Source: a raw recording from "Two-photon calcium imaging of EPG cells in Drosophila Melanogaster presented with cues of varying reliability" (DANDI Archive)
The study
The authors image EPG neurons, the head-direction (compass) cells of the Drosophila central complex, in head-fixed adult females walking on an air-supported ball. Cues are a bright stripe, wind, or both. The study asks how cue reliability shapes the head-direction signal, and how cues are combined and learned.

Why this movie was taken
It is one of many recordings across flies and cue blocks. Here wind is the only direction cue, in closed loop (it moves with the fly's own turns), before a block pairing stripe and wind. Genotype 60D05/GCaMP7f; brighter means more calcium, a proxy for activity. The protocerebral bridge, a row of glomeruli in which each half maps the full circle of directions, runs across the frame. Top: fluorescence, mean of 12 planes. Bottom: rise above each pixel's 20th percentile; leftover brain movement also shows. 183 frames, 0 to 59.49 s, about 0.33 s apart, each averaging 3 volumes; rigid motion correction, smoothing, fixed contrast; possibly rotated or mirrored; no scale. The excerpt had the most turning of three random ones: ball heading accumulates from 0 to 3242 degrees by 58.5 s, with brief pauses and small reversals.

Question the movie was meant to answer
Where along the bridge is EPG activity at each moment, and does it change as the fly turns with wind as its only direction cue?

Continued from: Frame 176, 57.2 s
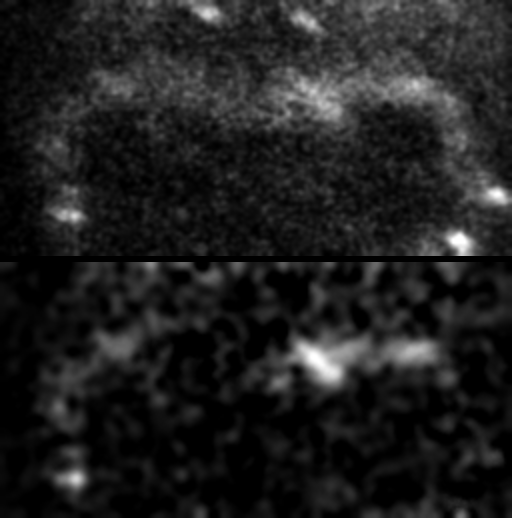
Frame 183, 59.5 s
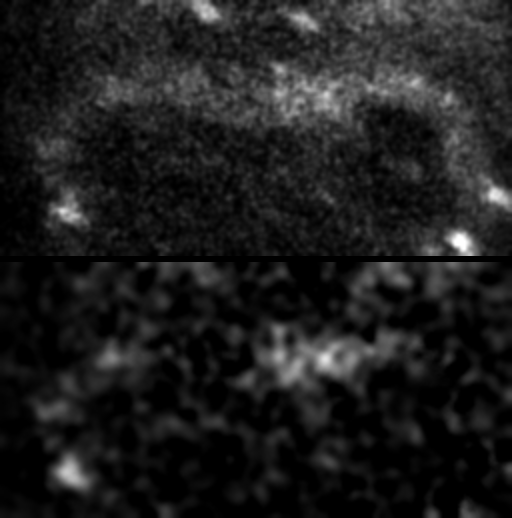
The EPG bump stops travelling as the fly slows, strengthens in place, then fades over the medial part of the stronger half. GCaMP7f peaks there at 57.5 to 57.9 s, with a flank reaching the shoulder, while the partner fills the opposite shoulder and upper arm, clear of the probable cell body. That secures the paired shift whose partner was weak at 57.2 s. The shoulder flank re-brightens and persists to 59.2 s, so the bump is broad here. By 59.5 s only weak activity remains, spread slightly nearer the midline.

The ball turned only about 50° from 57.2 to 58.5 s, and heading is not recorded after that, so a nearly stationary bump held by recurrent excitation fits slower turning. Its place does not fit so well: the fly is near the heading at which it paused around 34 to 36 and 42 to 45 s, yet the bump is now away from the seam.

Overall, paired EPG activity moves along the bridge and its place depends on the fly's heading, but it does not rotate steadily with the fly. With a stripe, this fly's bump follows heading closely; with wind alone it follows in part, slips, and often moves the wrong way.

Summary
EPG neurons carry one heading signal, a bump of activity kept compact by recurrent excitation and broad inhibition in the ellipsoid body (known from other work) and copied into both halves of the bridge. Turning inputs push it around; wind should anchor it. GCaMP7f showed no clear bump at 0.0 s, then paired mid-half bumps by 2.0 s. The copies shifted together throughout, one moving laterally as the other moved medially, and split across medial and lateral ends at the map's seam. The ball turned almost always one way, for which the same fly with a stripe moves its bump toward the midline in the stronger half (the tracking direction). Here the bump did so near 7.8 to 8.5, 20.6 to 21.9, 26.5 to 27.8, 45.8 to 47.1, probably 50 to 52, and 54.6 to 57.5 s. It went the opposite way at 3.3 to 4.2, 11 to 12, 16.3 to 19.3, 39.6 to 41.8, 47.1 to 50.0 and 52.3 to 53.6 s. It held at the seam at 34.0 to 37.6 and 41.8 to 45.8 s, mostly while the fly paused, and faded and re-formed near 28.8, 38.2 and 51.0 s.

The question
Partly answered. EPG activity has no fixed place: the stronger copy lies mid-half at 19.3 s, medially at 34.0 s, on the lateral arm at 48.4 s and weakly medial at 59.5 s. Its place depends on ball heading more than in time-shifted controls: mostly mid-half at headings of about 75 to 250°, and mostly at the seam near 290 to 350°, with exceptions around 27 to 28 and 58 s. But it does not follow rotation one for one. Over nine ball turns it made no matching run of laps; its excursions were mostly swings out and back. Bump and heading were poorly locked in the tracking direction (0.34 on a scale of 0 to 1), against 0.88 for the same fly with a stripe and 0.69 and 0.83 for two other flies with wind. Position is ambiguous in weak phases, such as 24.2 to 25.5, 30.7 to 33 and 51.0 s. Whether wind or self-motion moves the bump still needs wind angle and trials that separate them.

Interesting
1. The bump sometimes moved against the direction expected from the fly's turn, for example at 39.6 to 41.8 s, or moved while the fly was nearly still (11 to 12 and 28.1 to 29.1 s). Wind may pull the bump toward certain places, or a weakly anchored bump may drift. The movements and the low turning are moderately secure, their cause is not. Test: rotate the wind while the fly stands still, and compare with no-cue blocks.

2. During two pauses one full turn apart (ball heading about 320 to 340°), the bump sat at the seam both times. This fits anchoring to the external direction, but the visit near 58 s differs. Low to moderate confidence. Test: shift the wind's offset and see whether the place shifts with it.

3. The bump repeatedly collapsed and re-formed, sometimes elsewhere. Its strength did not rise with turning speed here (average peak about 40% in both slow and fast periods), so slow turning is not a sufficient reason for the fading. Weak wind drive, conflict between inputs, or brain movement may contribute. Test: image faster, and ask whether the offset from heading changes across collapses.

